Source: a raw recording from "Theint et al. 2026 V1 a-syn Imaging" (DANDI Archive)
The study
Lewy body dementias involve alpha-synuclein aggregates in cortical neurons and impaired visual perception. The authors injected primary visual cortex (V1) of Thy1-jRGECO1a mice with alpha-synuclein pre-formed fibrils, which seed aggregates, or a control solution, and imaged the mice awake through a cranial window over the following months.

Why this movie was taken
It is one of many recordings collected to follow spontaneous and visually evoked activity. This one shows upper-layer V1 of a head-fixed mouse facing a black screen, 3 months after injection; the file does not say which injection. Left: fluorescence of jRGECO1a, a red calcium indicator that brightens in neurons and their processes when they fire; it does not report aggregates. Right: same field, rise above each pixel's 30th percentile in this clip (dF/F, black 0%, white +68%); faint flickering grain is photon noise. Excerpt of 600 of 3000 raw frames (10 per s), 4 averaged per frame: 150 frames, 0.4 s apart, 0 to 59.6 s. Pixels 1.1 µm, each panel about 410 µm wide. Frames were rigidly aligned; motion in depth remains and bleaching is uncorrected. No stimulus times are given. The clip was not chosen for its content and may be uneventful.

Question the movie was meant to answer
Without a visual stimulus, which parts of the field change in brightness, when, and are the changes separate or shared?

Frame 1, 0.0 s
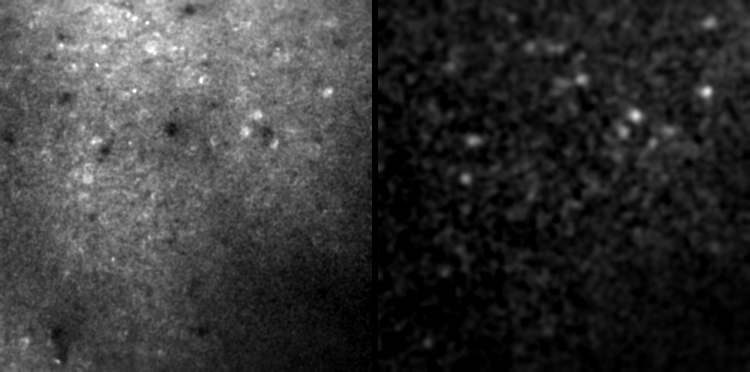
Upper-layer V1 of this awake mouse is sparsely active as the clip opens. About ten spots, each roughly the width of a cell body, already sit above their own baseline, while most of the field stays near it. The clearest are a close pair of cells beside a dark gap and a third cell nearer the field's edge; each matches a bright soma in the raw fluorescence.

Thy1 drives jRGECO1a mainly in excitatory pyramidal neurons. Spikes open voltage-gated calcium channels, calcium binds the sensor, and the soma brightens within a fraction of a second. The signal also fades fast once firing stops: half-decay in V1 of anaesthetised Thy1-jRGECO1a mice is 0.11 to 0.18 s (PMC6181368). A soma bright for a second or more has therefore probably kept spiking. The haze between somata is neuropil, the mesh of dendrites and axons whose signals blur together. Dark round gaps are probably blood vessels, and the dim corner may lie under a vessel or receive less light, so its darkness does not show silent neurons.

With only a black screen, activity should reflect recurrent cortical input and the animal's arousal or movement. The clip tests whether cells fire separately or share events with neuropil. One frame cannot show when these cells began firing, or exclude slight depth motion or early bleaching, and it says nothing about aggregates.

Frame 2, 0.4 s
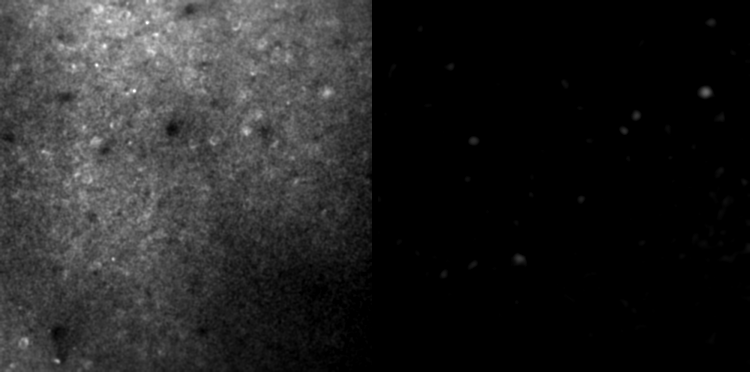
The whole field, neuropil and somata alike, drops together by about 13% within 0.4 s, and the cause is open. Fluorescence falls almost in proportion everywhere, to about 9% below baseline, which could be a shift of the brain in depth, an ebb of shared neuropil activity, or less excitation light. The anatomy gives little help: the vessel gap and the close pair beside it keep their outlines, and the cells in view change no more than between other frames. With this sensor's fast decay, 0.4 s is enough for an active signal to fade, but fading alone would only return tissue to baseline, not below it.

Against this drop, the cell near the field's edge stays the most elevated, so it probably still holds calcium from recent firing. The close pair remains above its surroundings but much weaker, as calcium clearance would predict. One soma-sized spot lower in the field stands out for the first time; it may have fired, or simply moved into the imaging plane. Some of the opening frame's elevated spots may likewise have reflected focus.

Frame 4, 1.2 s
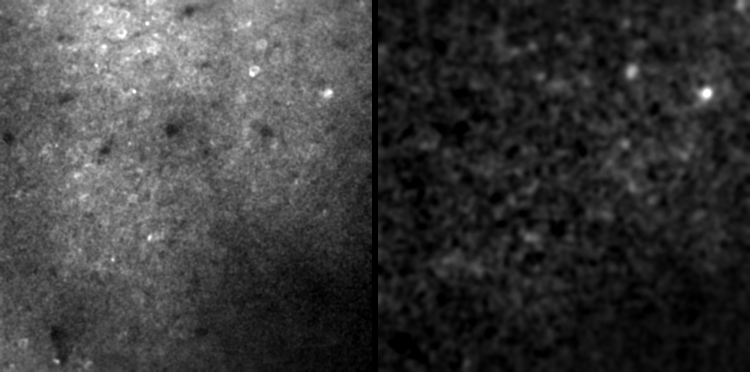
The imaged tissue probably moves to a different depth by 1.2 s, and two cells stand out as likely active. Neuropil and somata stay low through 0.8 s, then rise together by nearly a fifth within one 0.4 s step, to about 9% above baseline. The vessel gap's outline and the visible set of somata change too, which favours depth movement, though a shared neuropil rise could contribute.

Several somata sharpen in raw fluorescence with little dF/F, so they are near their normal brightness, simply in better focus. The cell near the field's edge fades and smears at 0.8 s, then becomes the brightest in the field. A ring-shaped neighbour, its sensor-filled cytoplasm surrounding a dark nucleus, also rises well above baseline. Both probably fired, although refocusing may inflate the rise and its apparent synchrony.

The close pair has largely faded, and the lower spot noted at 0.4 s no longer stands out, so that spot was more likely a focus effect than firing.

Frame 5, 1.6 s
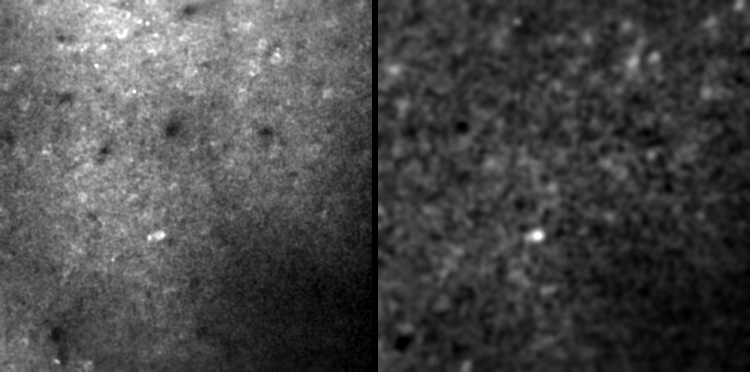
The plane through V1 has probably stayed displaced in depth, and a different soma now dominates the field. The edge cell falls from brightest to only slightly above baseline within 0.4 s and nearly vanishes from the raw fluorescence, while the ring-shaped neighbour loses its clear outline and a vessel gap changes shape. Calcium clearance could dim both cells that fast, but it would not alter the vessel. Their peaks at 1.2 s therefore look more focus-dependent than I suggested, and firing there is uncertain.

A soma lower in the field, beside a small bright spot already visible at 1.2 s, brightens abruptly. It may have fired a burst, or just entered the plane; a gradual dimming while its outline stays in view would favour calcium. Neuropil rises further across much of the field, to about 15% above baseline, roughly a quarter above its low at 0.8 s. That strong shared rise could be distributed synaptic and dendritic activity, but the change in depth could produce it too.

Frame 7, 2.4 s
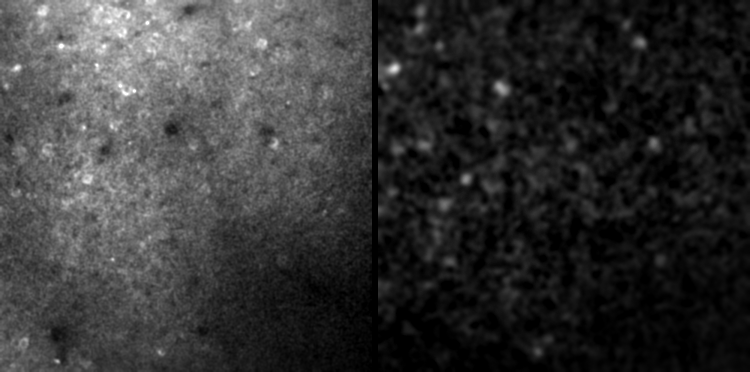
V1 tissue probably keeps moving through the imaging plane, yet the lower soma of 1.6 s now looks more like a brief calcium event. Its signal falls in steps, from strongly elevated at 1.6 s to about half at 2.0 s, when its outline is still a dim ring, and to near baseline by 2.4 s. That is slow enough for calcium clearance. Its small bright neighbour dims over the same steps, however, so a change of slice may have added to the fall.

At 2.0 s two other somata become the most elevated, one at the field's margin and one with a crisp ring of cytoplasm around its nucleus. Both stay above baseline but dim by 2.4 s, as calcium clearance would predict. However, the ring breaks into a few bright fragments, which suggests a different slice through the cell or its neighbours.

Neuropil falls in two steps to about 5% above baseline while several scattered somata sharpen and rise modestly. Shared neuropil activity may be ebbing, and a depth change probably contributes.

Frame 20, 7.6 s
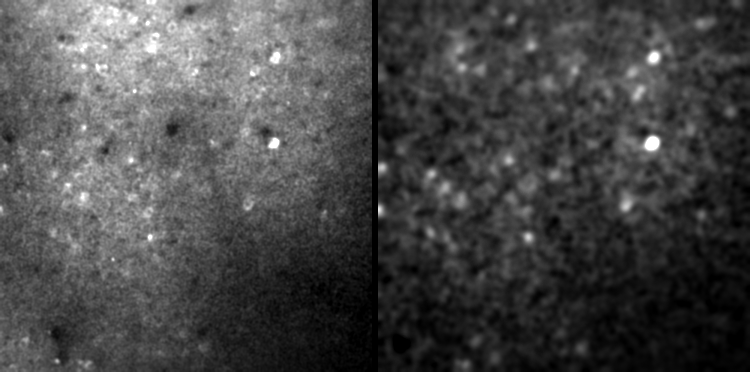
Two V1 neurons now give the first good cases for firing on their own schedules, whereas the widespread rise at 7.6 s remains ambiguous. One soma, in the field's left half, is a dim ring at 2.4 s, brightens from 3.2 to 3.6 s and returns to a ring by 4.0 s. It is then the brightest by far at 6.0 s, while neuropil sits at or below baseline. Seeing it dim and bright in similar-looking tissue favours two calcium transients, probably spike bursts.

The second neuron, a crescent of cytoplasm against a dark vessel gap, is elevated at 3.6 s and again at 4.8 s. It begins to rise once more at 7.2 s and by 7.6 s has filled in as the brightest cell, so it probably fires repeatedly. A soma above it, elevated at 3.6 s too, rises with it at 7.6 s.

The whole field dips about 9% below baseline at 5.2 s and recovers over the next second. By 7.6 s neuropil and many somata rise together, perhaps through shared cortical input or arousal, but depth motion probably contributes.

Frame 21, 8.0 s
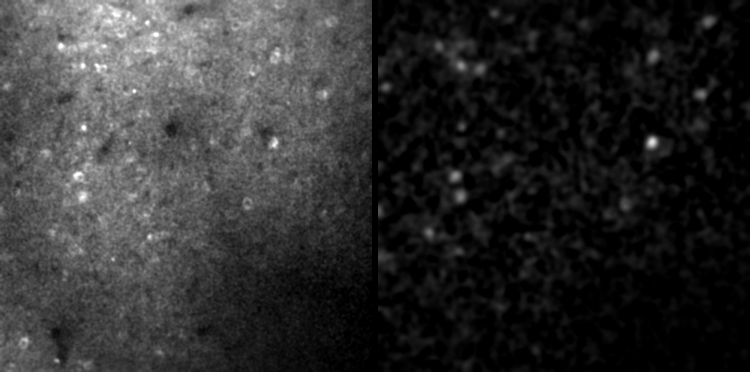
The shared rise collapses within 0.4 s, leaving the soma beside the dark gap as the field's most elevated neuron. Neuropil falls by about a tenth, from well above baseline back to near it almost everywhere. That speed does not decide the cause: this sensor fades by half in under 0.2 s, so an ending shared input could drop this fast, and so could a change of depth. Several somata sharpen into rings or appear for the first time, including one in the left half and others near the margins, which favours some depth motion, but such turnover also occurs between frames of steady brightness.

The gap-side soma dims to about half its peak but stays far above its surroundings, with part of its crescent returning beside an unchanged gap. This fits residual calcium, or a few further spikes, after a burst. The second bright soma of 7.6 s also drops, to weakly elevated, leaving dim ring-like outlines at its site. It probably fired too, though a changed slice through it or a neighbour remains possible.

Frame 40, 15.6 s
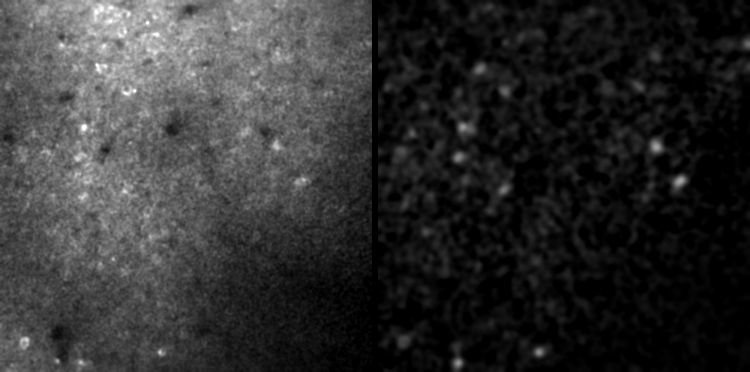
V1 firing still looks separate from cell to cell, with the strongest and longest signals now in the left half. The ring-shaped soma that burst at 3.6 and 6.0 s saturates at 12.4 and 12.8 s, dims, and peaks again at 14.0 s. Because this sensor fades within a fraction of a second, such a signal probably means sustained or repeated spiking. A close neighbour above it peaks in between, at 13.2 s, and two rings further down rise at 14.0 to 14.4 s, so adjacent cells take turns. In the right half one soma is by far the brightest of its region at 13.6 s and fades over the next two frames, a probable burst. All have dimmed by 15.6 s.

The ring-shaped neuron in the corner near the elongated vessel gap is elevated from 10.0 to 11.2 s, while almost all neuropil is below baseline. The fine structure of quiet tissue far from it changes in step, so a shift in depth, rather than a burst, probably explains much of it. The cell touching it brightens separately at 11.6 and 14.4 s. The gap-side soma, near baseline by 9.2 s, is modestly elevated again at 14.4 and 15.6 s, through weak firing or refocusing.

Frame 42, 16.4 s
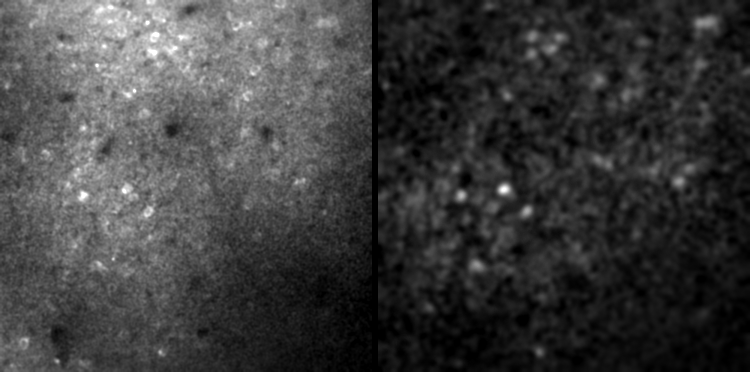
V1 tissue probably shifts in depth again by 16.4 s, while a few left-half neurons may also be firing. At 16.0 s neuropil stays near or below baseline as a left-half soma brightens. That soma is still elevated at 16.4 s although its surroundings change, so a calcium transient is plausible.

A nearby soma, modestly elevated at 15.6 s and weaker at 16.0 s, becomes the field's brightest at 16.4 s, and a ring-shaped neighbour appears with it. They could share local recurrent input, but a cluster of rings near the top margin sharpens in the same step, a vessel gap lengthens and neuropil rises widely. Refocusing could therefore produce the apparent co-activity, with a shared input possibly adding to it.

The gap-side soma fades by 16.0 s and nearly disappears by 16.4 s, so its latest rise remains unproven as firing. The cell below it dims but stays above baseline.

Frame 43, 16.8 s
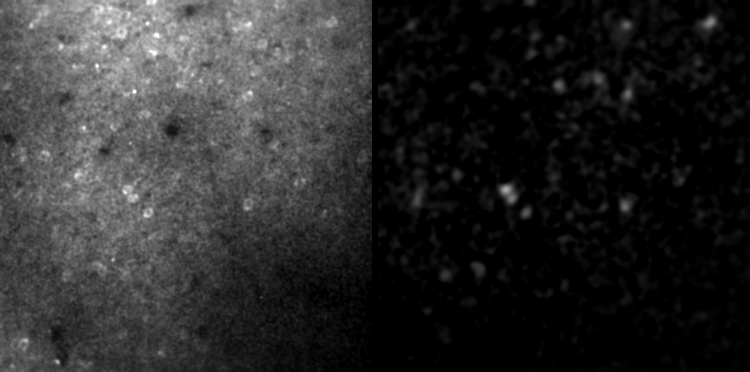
V1 tissue probably moves in depth once more, and the 16.4 s neuropil rise collapses within 0.4 s, much as at 8.0 s. Neuropil falls to or below baseline almost everywhere and the ring cluster near the top margin loses its outlines, while a few scattered somata become visible elsewhere, including a crisp ring to the right of the active left-half group. A shared input ending could contribute, but it would not swap the visible cells.

The soma that was brightest at 16.4 s dims yet stays the most elevated, and its ring-shaped neighbour also remains above baseline. Persisting against the field-wide drop favours residual calcium after firing in both. A second ring now touches the brightest soma; it may have fired or just entered the plane.

The bright soma to their left, probably the one I credited with a transient at 16.0 s, almost vanishes from the raw fluorescence. Calcium clearance should leave a dim ring, so that case is now weaker.

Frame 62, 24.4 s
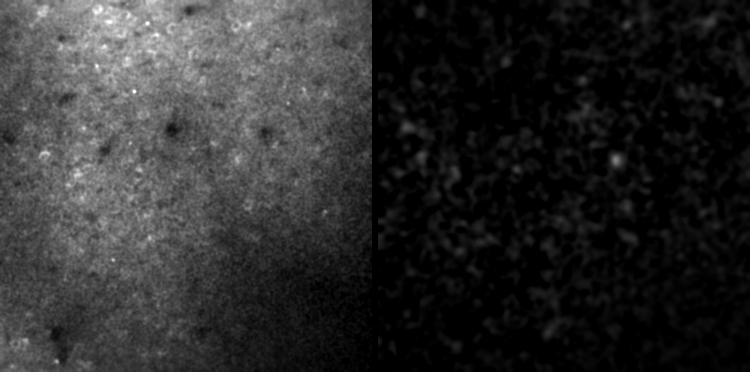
V1 is quiet by 24.4 s, but before that the vessel-side neuron fires again, by itself, in the interval's strongest event. Its crescent beside the vessel gap, the same site that was bright at 4.8 and 7.6 s, rises from 21.6 s, is by far the field's brightest at 22.4 s with neuropil near baseline, dims at 22.8 s and is a faint crescent by 23.2 s. The gap keeps its place throughout, so a spike burst and calcium clearance explain this better than refocusing.

A soma near the top margin, modestly elevated at 16.8 s, is among the brightest at 18.0 and 19.2 s and back near baseline by 20.8 s. It probably fired too, though its brightness partly follows changes in the fine structure of the tissue, so focus may add. In the left half, one soma is elevated at 18.0 s while its lower neighbour is weak; by 20.8 s they have swapped, so they probably fired independently.

The 16.8 s group has faded by 18.0 s. At 21.6 s neuropil and several scattered somata rise briefly, perhaps by depth motion. Only one soma, below a vessel gap, stands out at 24.4 s; its blurred outline leaves firing uncertain.

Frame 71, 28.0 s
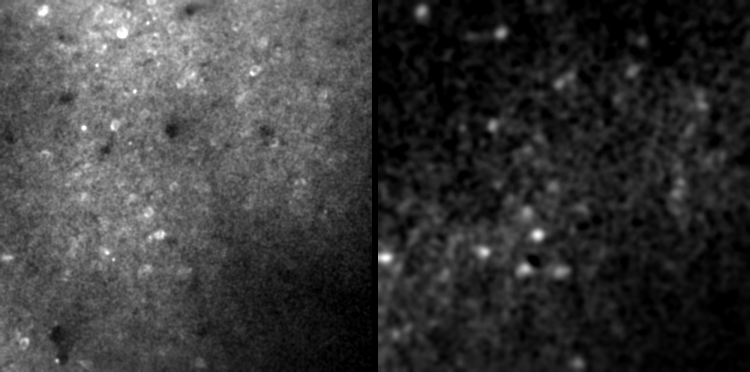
Individual V1 neurons fire in turn until 27.2 s, before a wider rise appears at 28.0 s. The best case is a left-half ring-shaped cell. It is near baseline at 24.4 s, brightens sharply at 24.8 s, fades by 25.6 s, then is modestly elevated again at 27.2 s, while neuropil stays low. This fits two calcium transients. A neighbour flashes with it at 24.8 s but not at 27.2 s, so they do not always act together. Just as that neighbour fades, the ring soma beside it that was so active at 12.4 s becomes elevated and stays so from 25.2 to 26.4 s, probably with repeated spiking.

In the corner by the elongated vessel gap, one of two touching rings is elevated from 25.2 to 26.4 s and the other from 26.8 to 27.6 s. The handover coincides with a change in the fine structure of quiet tissue far away, and the first ring's rise follows that structure closely, so it is probably a depth effect. The second is much brighter than depth would predict, so it probably fired, and it is fading by 28.0 s.

At 28.0 s neuropil and scattered somata rise together, most strongly in the lower left. Shared input or arousal could contribute, but many new cells appear, so refocusing remains likely.

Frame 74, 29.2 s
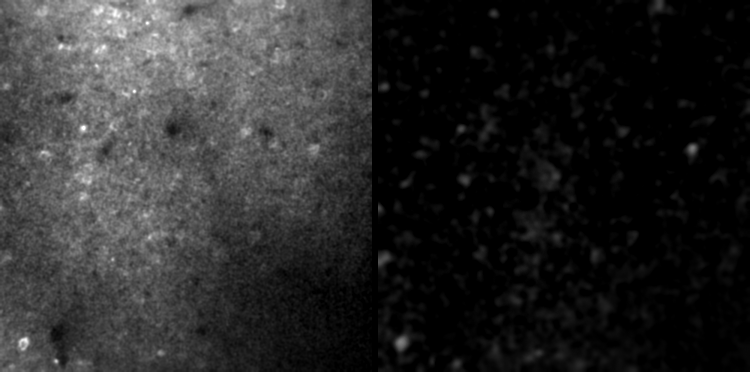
The wider V1 rise ends in two steps, and its lower-left cells fall together, through ended firing, loss of focus or both. At 28.4 s neuropil is still raised and several of those somata remain strongly elevated. By 28.8 s most have faded together, including the brightest ring-shaped one, whose outline is barely visible, and by 29.2 s neuropil is mostly at or below baseline. This sensor can fade within 0.4 s, so an ending shared input would suffice, but other cells appear as these go, so a depth change probably adds.

The cell at the left margin is the firmest case. It is strongly elevated at 28.0 s, peaks at 28.4 s, dims at 28.8 s and is weak at 29.2 s. This graded rise and fall across changing tissue suggests a burst and calcium clearance.

A ring in the upper left half dominates only at 28.8 s, so refocusing is as likely as a burst. In the corner by the elongated vessel gap, a ring near baseline at 28.8 s brightens by 29.2 s against the darkening field. Quiet tissue far away changes in step with it, as in its earlier rises, so depth motion probably explains much of this too.

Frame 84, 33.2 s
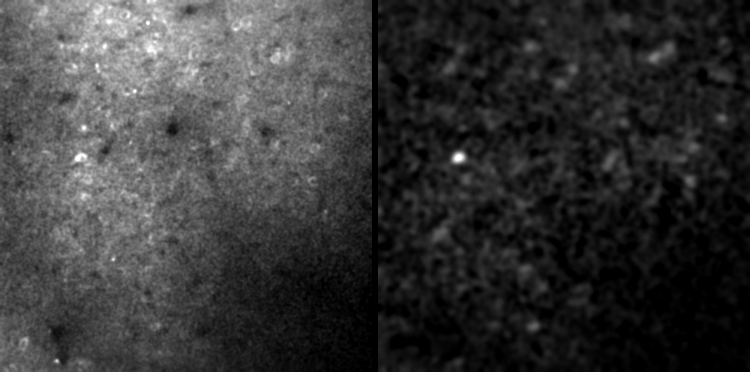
V1 neurons fire mostly in turn here, with a pair of left-half neighbours giving the strongest local co-activity so far. While neuropil stays low, one lower soma is bright at 29.6 s and peaks at 30.0 s, and another, to its upper left, dominates at 30.4 s as the first fades. Two closely spaced somata above them, about 27 µm apart, then rise over 30.4 to 30.8 s and are the brightest at 31.2 s. Both weaken gradually by 32.0 s, when the upper is still a clear ring. Rise and fall are spread over four or more frames and little of them follows the surrounding structure, so both cells probably fired bursts together; shared recurrent input could link them.

The corner cell beside the elongated vessel gap returns near baseline by 30.0 s yet keeps its ring. A visible resting ring does not exclude focus, because a slightly different slice can leave the same outline dimmer.

By 33.2 s neuropil rises modestly and another left-half soma dominates, the neighbour that peaked at 13.2 s. Its site was inconspicuous at 32.4 s, so it may have fired or entered the plane.

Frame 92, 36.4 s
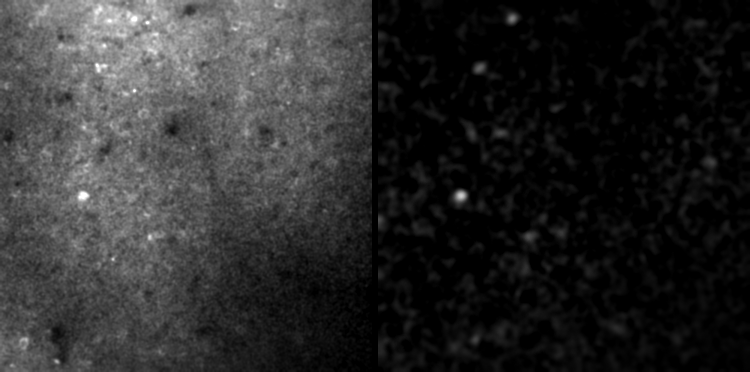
One left-half V1 neuron now gives the clearest sustained calcium signal of this stretch, probably from repeated spiking. Its soma is already visible near baseline at 33.2 s, is modestly elevated at 34.4 s and weaker at 34.8 s. It then brightens sharply at 35.2 s, peaks at 36.0 s, and dims by 36.4 s while neuropil drops to or below baseline. Outlasting changes in its surroundings favours firing over refocusing.

A companion roughly 55 µm away climbs from 34.4 to 34.8 s, peaks with it at 35.2 s, when neuropil and several other somata also rise, and has halved by 35.6 s before fading. This graded rise and fall fits a burst, so the two may have shared input, although a change of slice could sharpen the companion's loss.

The soma that dominated at 33.2 s falls by more than half at 33.6 s. Fast calcium clearance and passage through focus would both do this, but its brightness has not followed tissue depth, so a brief burst is plausible. A top-margin soma, the one bright at 18.0 s, is the field's most elevated at 34.4 s and probably fired as well. An upper left-half soma, elevated at 36.0 s and weaker at 36.4 s, may be clearing calcium.

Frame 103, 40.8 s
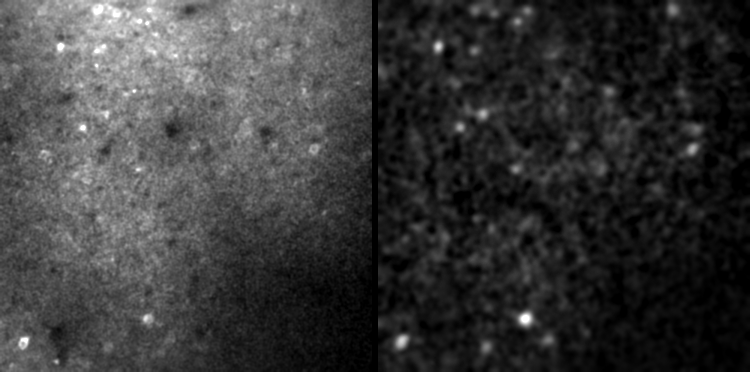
The corner cell beside the elongated vessel gap brightens for several seconds, but a sustained shift in depth probably explains most of it. It rests near baseline at 36.4 and 37.2 s, rises faintly at 38.0 s, is strongly elevated by 38.4 s, becomes the brightest at 40.0 s and stays elevated at 40.8 s. Neuropil is below baseline at 38.0 and 39.2 s, so shared input does not explain the rise. However, quiet tissue far from the cell changes its fine structure at the same time, and compact spots elsewhere brighten too. Only the peak at 40.0 s exceeds what depth would predict, so some spikes may have been added there.

The sustained left-half cell weakens by 37.2 s and is gone by 38.0 s, which fits clearance. Higher up, a compact spot about 7 µm across, without a dark nucleus, is weakly elevated; it stays visible most of the time and its brightness follows depth, so it need not have fired.

At 40.4 s the whole field smears, showing that the brain moved. By 40.8 s neuropil and scattered somata rise together, including a lower soma that is now brightest. Shared input or arousal accompanying the movement is possible, but the shift itself probably contributes.

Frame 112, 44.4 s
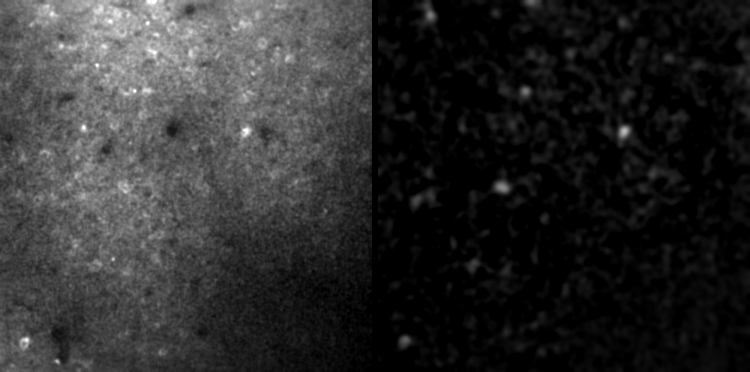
V1 neurons keep firing on separate schedules, and the firmest case is an upper right soma. It brightens at 41.6 s, peaks at 42.0 s, dims by 42.4 s and is lost by 43.2 s, as expected of a burst, with a faint return at 44.0 s. The corner cell beside the elongated vessel gap stays elevated from 41.6 to 44.0 s and declines slowly by 44.4 s. That is far slower than this sensor's decay and follows the depth-dependent structure of the tissue, so focus probably carries it, with perhaps a few spikes near 42.4 s. Its touching neighbour is different: it flares at 42.0 s and is already weaker at 42.4 s, beyond what depth predicts, so it probably fired.

The compact left-half spot stays elevated from 42.0 to 44.0 s and probably follows depth as well. Below it, the soma that was bright at 35.2 to 36.8 s flares again at 42.4 and 42.8 s and probably fired. Another lower left soma peaks at 42.8 s, and a further one flashes at 43.6 s.

The lower soma that was brightest at 40.8 s falls to about a third at 41.2 s and is gone by 41.6 s, which clearance alone could explain. By 44.4 s V1 is quiet except for a few somata; the brightest, beside a round vessel gap, appears in one step and remains ambiguous.

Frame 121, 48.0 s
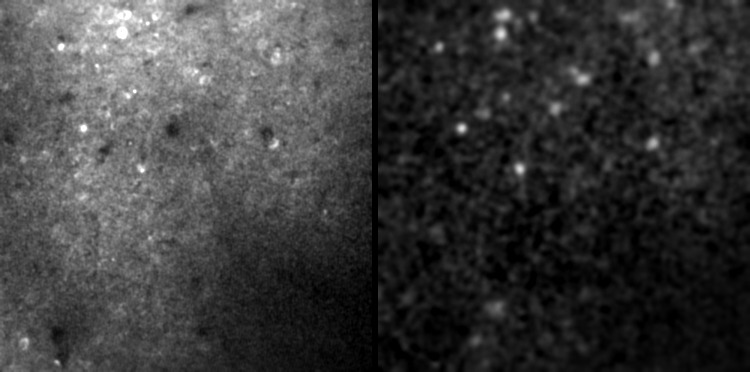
V1 neurons fire mostly separately until 47.2 s, then several rise together at 48.0 s. The best single case is the upper right soma that burst at 42.0 s. It is a faint ring at 44.8 s, is strongly elevated from 45.2 to 46.0 s, stands by far the brightest at 45.6 s while neuropil falls well below baseline, and is near baseline by 46.4 s. A signal held for about a second while the field first darkens and then recovers probably means repeated spiking.

The soma beside the round vessel gap declines in steps from 44.4 to 45.2 s, as calcium clearance after firing would predict. Three lower left-half somata are elevated at 44.8 and 45.2 s and weak by 45.6 s: local co-activity or a passing slice.

A soma near the top margin is bright at 47.6 s as neuropil begins to rise. At 48.0 s about nine scattered somata rise with neuropil about 8% above baseline; the brightest is a top-margin ring that was dim at 47.2 s and now fills in. A compact left-half spot was already visible at 47.2 s, and most others appear anew, so refocusing probably contributes beside any shared input or arousal. The corner cell keeps its ring near baseline and does not join.

